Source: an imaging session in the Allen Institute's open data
# One picture, several sets of cells: visual cortex in a mouse that could not wait

A mouse in training was supposed to hold its tongue until a flashing picture changed. It licked every 2.6 seconds instead, and since each premature lick postponed the change, it kept the same picture on the screen for up to four minutes. Its impatience produced an experiment that nobody had planned: what does primary visual cortex do when shown the same thing a hundred times in a row?

The dependable responses fell to a little under half and then held. But the responding cells did not stay the same. About once a minute, with nothing new on the screen, dozens of neurons dropped out and dozens of others took over, usually between one flash and the next. Eye movements are the likeliest cause, though they could not be checked. These switches brought a smaller version of the burst that marks a real change. The mouse showed no clear reaction to them, and its many false licks came almost entirely without such a burst.

## The circuit and the task

Primary visual cortex (V1) receives the retinal image through the thalamus, mainly in layer 4, and passes it up to layers 2 and 3. Each neuron there responds to particular features in a small part of the visual field, so a natural picture excites a sparse set of cells. Those cells weaken with repetition, which gives a new picture an advantage. Earlier work on this task suggests that such adaptation could itself be the memory that makes a change detectable (Hu and colleagues, 2021, PLoS Computational Biology).

Here 1,510 neurons were followed for an hour in one four-month-old male mouse. They lay in a column 400 µm wide, at eight depths from 47 to 318 µm, which runs from layer 1 to roughly the top of layer 4. Excitatory and inhibitory neurons alike carried the calcium indicator jGCaMP8s, concentrated in their cell bodies, and the two kinds cannot be told apart. Activity is given as the percentage change in fluorescence (ΔF/F), which understates the responses of dim cells. A little screen light reached the microscope. It confirmed the stimulus timing and was subtracted along with the glow of the tissue around each cell.

The head-fixed mouse stood on a disc and saw one of eight natural pictures for 250 ms, every 750 ms, with grey in between. Licking just after a change earned water. It aborted 94% of its 1,248 trials by licking early, so 4,797 flashes contained only 68 changes. A series of identical flashes lasted a median of 53 repeats, and the longest 338. All numbers below come from this one session.

## An unchanged picture can move to different cells

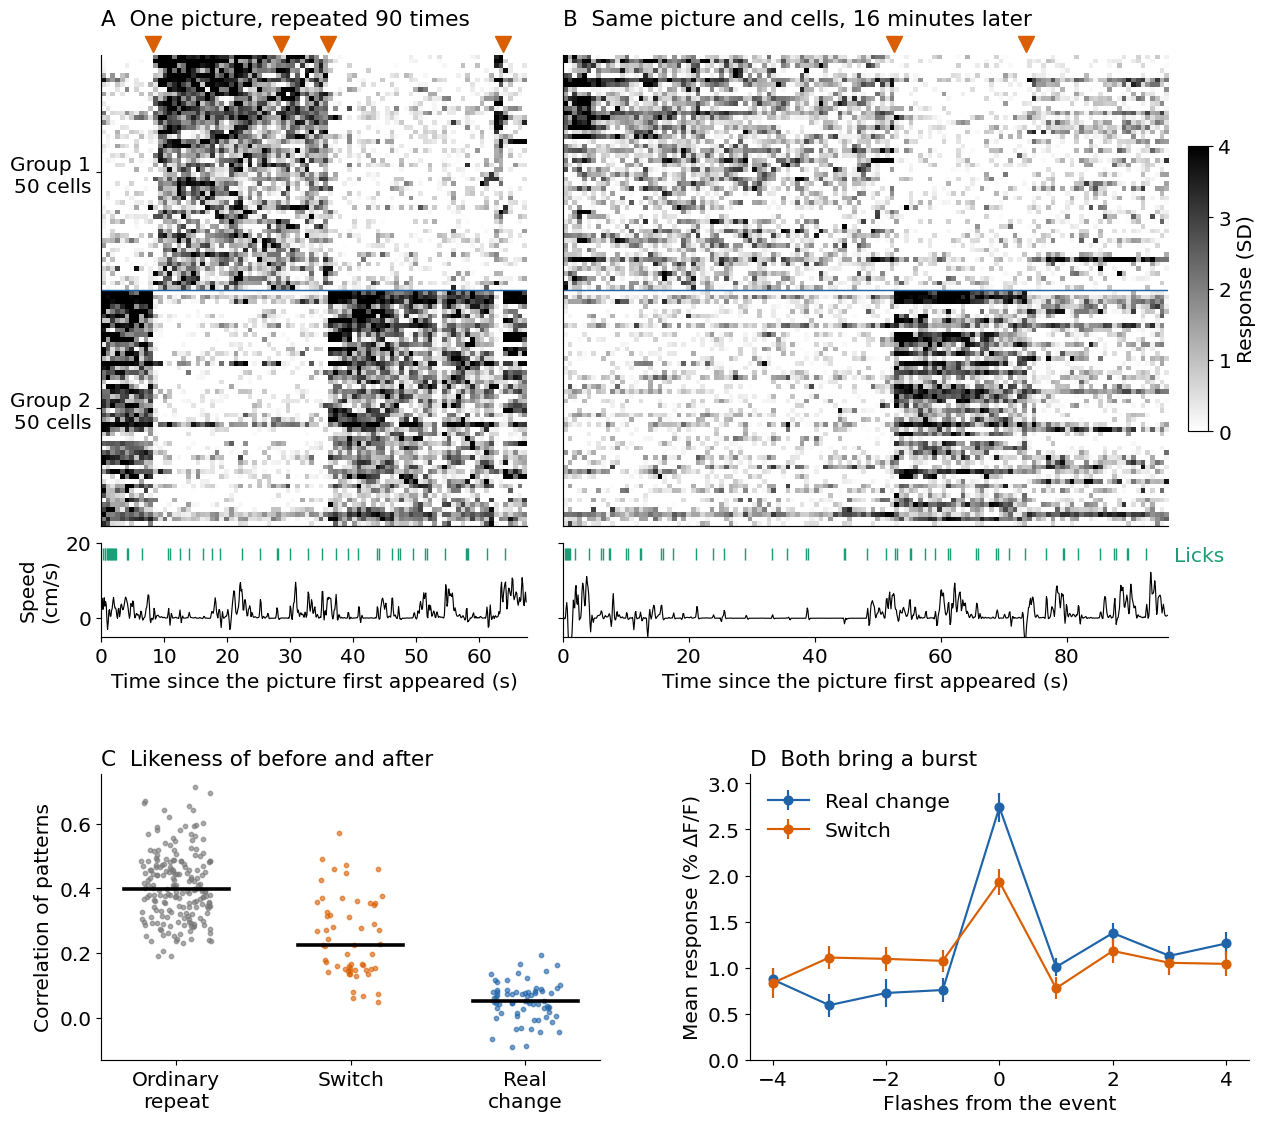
Panel A shows one of the clearest examples, with one row per cell and one column per flash. Group 2 answers the picture for eight seconds. Group 1 takes over for nearly half a minute, and then group 2 returns. In a series sixteen minutes later, the same two groups again take turns (panel B). Orange triangles mark the switches.

The hour held 57 switches, counted as jumps in the population pattern at least as large as the smaller real picture changes. Nearby cut-offs gave 44 to 72. Only about six appeared when the flashes of each series were shuffled, and about two when each cell kept its own slow fluctuations but lost its timing relative to the others. Switches occurred for all eight pictures, in 35 of the 69 series, and throughout the hour, often in clusters.

In a typical switch 51 cells stepped sharply up and 36 stepped down. At a real change about 70 stepped up and 37 down, and at an ordinary repeat nine moved each way. The column switched as a unit: cells above and below 180 µm placed the jump on the very same flash in 80–89% of cases, where chance would give 14%.

The replacement was partial. Activity patterns before and after correlated at 0.40 across an ordinary repeat, 0.23 across a switch and 0.05 across a real change (panel C). Enough was preserved for the population to identify the picture on 99% of the flashes just after a switch.

Most switches also brought a burst lasting one flash (panel D). The mean response of all cells rose from 1.1% to 1.9% ΔF/F, against 0.7% on ordinary repeats at the same walking speed. A real change gave more than twice that rise, reaching 2.7%. In both cases much of the burst came from cells outside the group that took over. They may be fresh cells that adapt after one flash, although a signal related to movement could also contribute.

## The alternative groups depend on the picture

The switching groups were not a fixed pair of teams. Two switches under the same picture tended to move the same cells even when more than ten minutes apart. The correlation between their patterns, ignoring direction, averaged 0.18 and reached 0.53, though it was strong for only three of the eight pictures. Under different pictures it averaged 0.04. Rising and falling cells were intermingled across the field. About four in five of the rising cells were not among that picture's strong, dependable responders.

Shared variability had a matching structure. Across all pairs of cells, flash-to-flash fluctuations were barely correlated (0.01, or 0.04 with lighter background subtraction). The largest common fluctuation held only 2.4% of the variance and followed walking. Cells driven by the same picture were more closely tied while that picture was showing: 15% of such pairs correlated above 0.2 and 14% below −0.1, where chance would give 1% and 7%. These partnerships recurred in separate series (correlation 0.53). Two cells that prefer the same picture can therefore answer it at different times.

What throws the switch? Movement accompanies it. The mouse was moving just before 86% of switches, compared with 47% of flashes generally. But speed averaged 3.0 cm/s before a switch and 3.2 after, and the 21 switches with almost no change in speed were as large as the rest. Slippage of the brain under the microscope fits poorly too. It would affect the same cells whatever the picture, and during the grey gaps as well. The actual difference was specific to the picture and peaked with each flash.

My best guess is that the eyes moved. Head-fixed mice are known to make rapid eye movements of about 12 degrees when they try to turn their heads (Meyer and colleagues, 2020, Current Biology). Such a shift would put a different part of the picture on every receptive field at once. That would explain the abruptness, the agreement across depths, the link to body movement and the return of old groups.

Eye position was not available to check this, and one indirect test failed. A displaced gaze should outlast a picture change, yet an unusual pattern at the end of one series did not predict an unusual pattern at the start of the next (correlation 0.02). Competition between cell groups within the cortex remains possible.

## The mouse's false alarms were not V1's false alarms

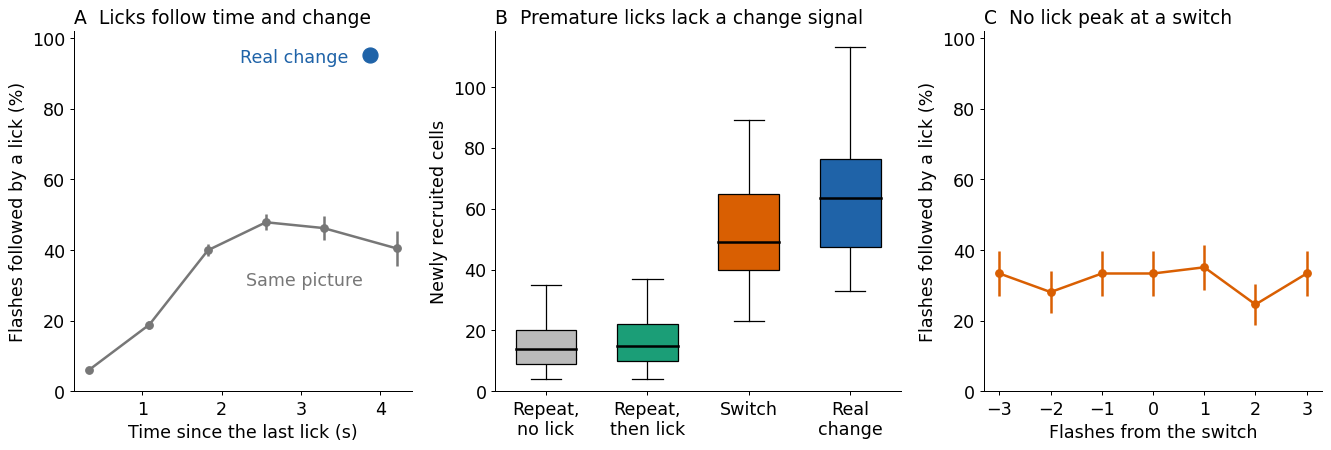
The mouse could see the changes. Leaving aside five free rewards, it caught 60 of 63, with a median delay of 340 ms. But it also ran on a loose clock (panel A). The chance that a repeated picture drew a lick climbed from 6% just after the previous lick to nearly 50% once two to three seconds had passed. That habit alone would have caught about 41% of the changes, and the mouse licked at seven of ten sham changes, when the picture stayed the same. Most premature bouts (63%) were a single lick, and they clustered about 400 ms after a flash, so the flashes helped to time them.

Did the cortex report a change before these errors? Very rarely (panel B, where boxes span the middle half of flashes). A real change recruited a median of 64 cells, meaning cells that responded far more than on the three preceding flashes. Among repeats arriving at least 1.5 seconds after a lick, the 748 that drew a lick recruited 15 cells and the 991 that did not recruited 14. On a scale where 0.5 is chance and 1 is perfect, recruitment separated changes from repeats at 0.98, but licks from waiting at only 0.55. The three missed changes recruited a normal 49 to 84 cells.

Nor did the population hold much other warning of a lick. Its pattern 150–200 ms into a flash predicted one at 0.54 on the same scale. Once the lick had happened, the pattern revealed it at 0.92, perhaps through the accompanying jolt of the body, since disc movement alone gave 0.84. This patch of V1 thus registered the action mostly after the fact. The urge to lick probably arose in circuits for timing and action, with the flash serving as a trigger.

The switches pose the opposite case. They recruited 49 cells, close to a real change, yet the mouse licked after only 33% of them, compared with 31% of the neighbouring flashes (panel C). It is tempting to conclude that the brain discounts changes it causes itself. Mouse V1 is known to receive a signal from the pulvinar, a thalamic nucleus, that distinguishes eye movements from motion in the world (Miura and Scanziani, 2022, Nature).

The evidence here is weaker than that conclusion needs. Licking was somewhat raised for several seconds around switches. Also, 37 of the 57 came within 1.5 seconds of a lick, when the mouse seldom licked again. Of the other 20, eleven drew a lick where about seven were expected, too few to settle the matter.

## Adaptation levels off, and part of it lasts for minutes

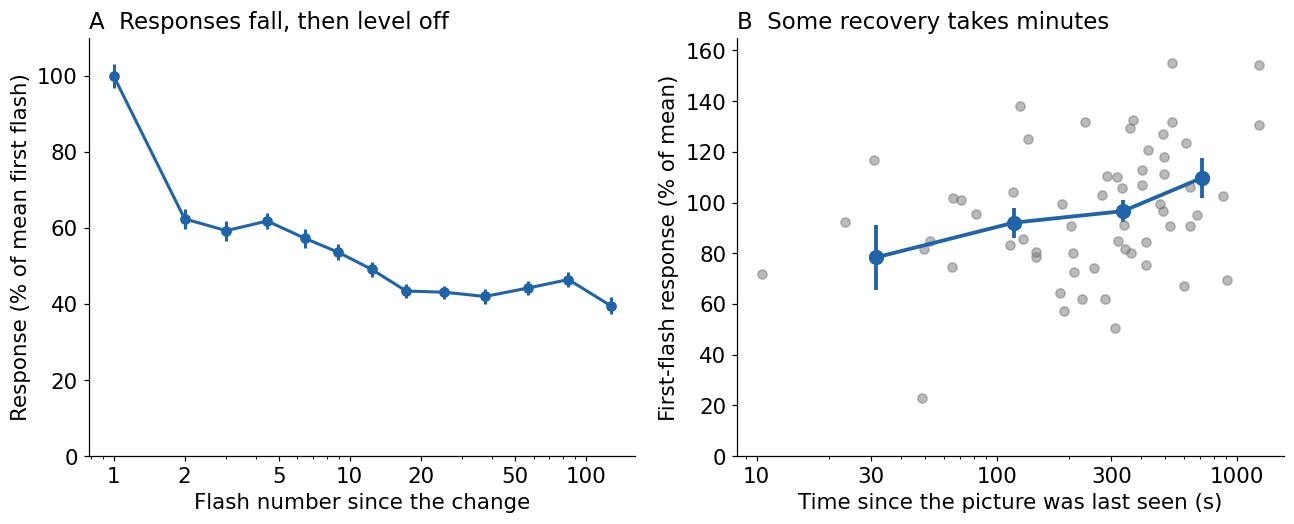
Cells that dependably preferred a picture answered its first flash with a rise of 23% ΔF/F on average. The second flash evoked 62% of that. A slower decline over the next 15 seconds brought the response to about 42% by the twentieth flash (panel A). After that, little more was lost. Flashes 41 to 80 evoked 44%, and flashes beyond the hundredth 39%. With walking taken into account, a slight decline remained, under three percentage points for each doubling of the number of repeats. Other cells faded further: those that answered first flashes in other series settled near 30%, and the mean of all cells near 20%.

The exact size of the first drop is uncertain, because calcium left over from one flash raises the starting point for the next. Measured from a fixed baseline, the second flash gave 85% and the plateau 51%. The mouse also stopped to drink within those first seconds. Either way, the picture never faded from the circuit. Beyond the hundredth repeat, the population still identified it on 97% of flashes.

The cells also carried a modest trace of pictures that had left the screen (panel B). A picture returning within a minute evoked 78% of the average first-flash response. One absent for more than about eight minutes evoked 110%. The extremes rest on only 6 and 13 returns, but the trend held across all 61 (rank correlation 0.34, p = 0.007, or as low as 0.23 with other choices of cells). It survived allowing for speed, picture and time in the session.

Short-term depression of synapses, the mechanism modelled by Hu and colleagues, acts over seconds and could explain the quick drop. A trace lasting minutes probably needs a second, slower process, such as a gradual change in excitability or inhibition. Other work shows that V1 scales its response to how common a stimulus has been (Tring and colleagues, 2023, Nature Communications). The slow trace may be the same accounting at work.

## Walking strengthens the picture and quiets the gaps

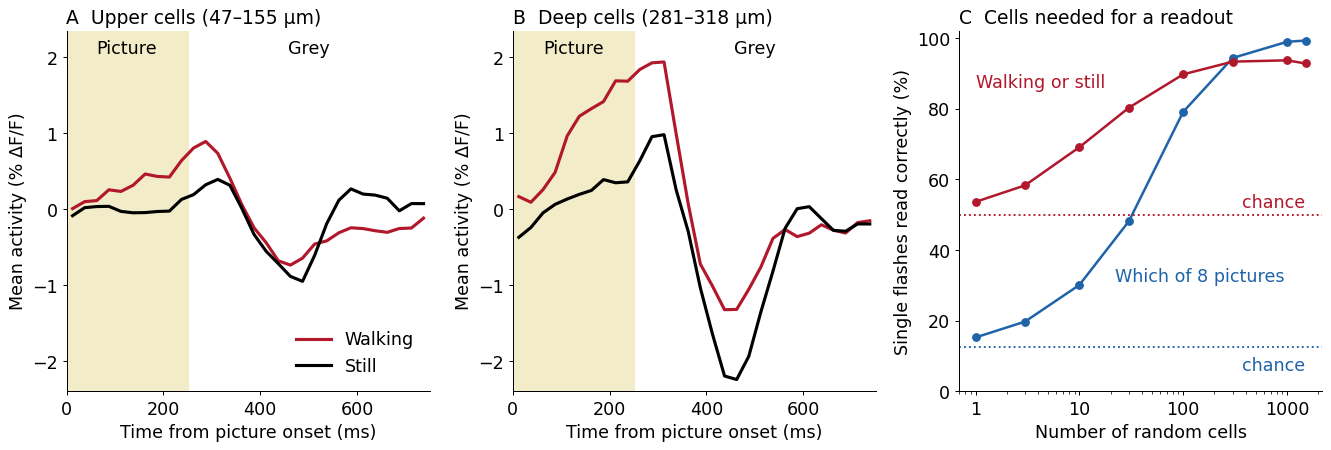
This mouse never ran fast. It walked at more than 2 cm/s during 34% of flashes and stood still during 29%. Even that gentle movement raised the responses of picture-preferring cells by 44%, with an increase in 49 of the 54 series that contained both states. Such a gain is well known in V1.

Late in the grey gaps, walking more often did the reverse. It lowered activity in 38% of cells (about 60% with lighter background subtraction) and raised it in 16%. Averaged over the whole cycle, the two effects nearly cancelled, so walking mainly concentrated activity into the moments when a picture was present.

The balance depended on depth (panels A and B). Over the whole cycle, walking suppressed 39% of upper cells and excited 16%, whereas deep cells split evenly, 28% against 29%. The 49 cells nearest the surface stood apart, with 53% excited by walking. They were visual too: although only a third as bright as other cells, two thirds rose or fell with the flashes. At that depth they are probably layer 1 inhibitory neurons. They could be one route by which movement quiets the cells beneath, although nothing here tests that connection.

## The end of each picture sets off a dip and a rebound

When the mouse was still, the largest swing in average activity came after the picture had gone. Activity peaked about 60 ms after the picture vanished, fell to a trough at about 210 ms, and rebounded at about 350 ms. The trough followed all eight pictures and was largest in the deep cells, though the surface cells dipped as much for their brightness. It was detectable in 30% of individual cells, or 57% with lighter background subtraction, including many that no picture drove strongly.

Measured against the level late in the grey gap, the dip was 0.9% ΔF/F during stillness and 0.35% during walking. It was deeper during stillness in 48 of 54 series. It remained when the mouse neither walked nor licked, which argues against a movement artefact, and it comes too late to be screen light.

The peak and rebound are spaced like one cycle of a rhythm at 3 to 4 Hz. Familiar stimuli are known to evoke oscillations near 5 Hz in mouse V1 (Gao and colleagues, 2021, Journal of Neuroscience), and locomotion damps oscillatory responses there (Horrocks and colleagues, 2024, Nature Communications). My guess is that the offset of the picture triggers a wave of inhibition, or a pause in thalamic input, followed by a rebound. One cycle cannot establish a rhythm, however.

## Few cells respond strongly, and few are wholly indifferent

Only 27% of cells gave a dependable response above 5% ΔF/F to any picture, or 38% with lighter background subtraction. Two thirds of these responded that strongly to just one picture, and each picture drove 2–10% of the population. Strong responders made up 15% of upper cells and 45% of deep ones. This fits a circuit that grows sparser as signals rise from the input layer.

Weak influence was far more widespread. With hundreds of repeats available, 77% of cells showed some dependable rise or fall to at least one picture. Just 122 cells, or 8%, showed no flash response, no picture preference and no response to change. More than half of these produced clear calcium transients, and 53% tracked walking. Eight pictures sample very little of vision, so many are probably tuned to something that was not shown.

Because strong responders are scarce, reading out the picture took many cells (panel C above). From a single flash, in series not used to train the readout, 10 random cells named the picture 30% of the time, against a chance level of 12.5%. Thirty cells reached 48%, 100 reached 79%, 300 reached 94% and the whole population 99%. Walking could be told from stillness 80% of the time with 30 cells and 90% with 100. A hundred cells also separated changes from repeats at 0.93, on the scale where 1 is perfect.

A few hundred neurons in this column therefore carried nearly everything the task required, even after minutes of repetition and despite the turnover in which cells responded. What this mouse still lacked was the restraint to wait for their signal.

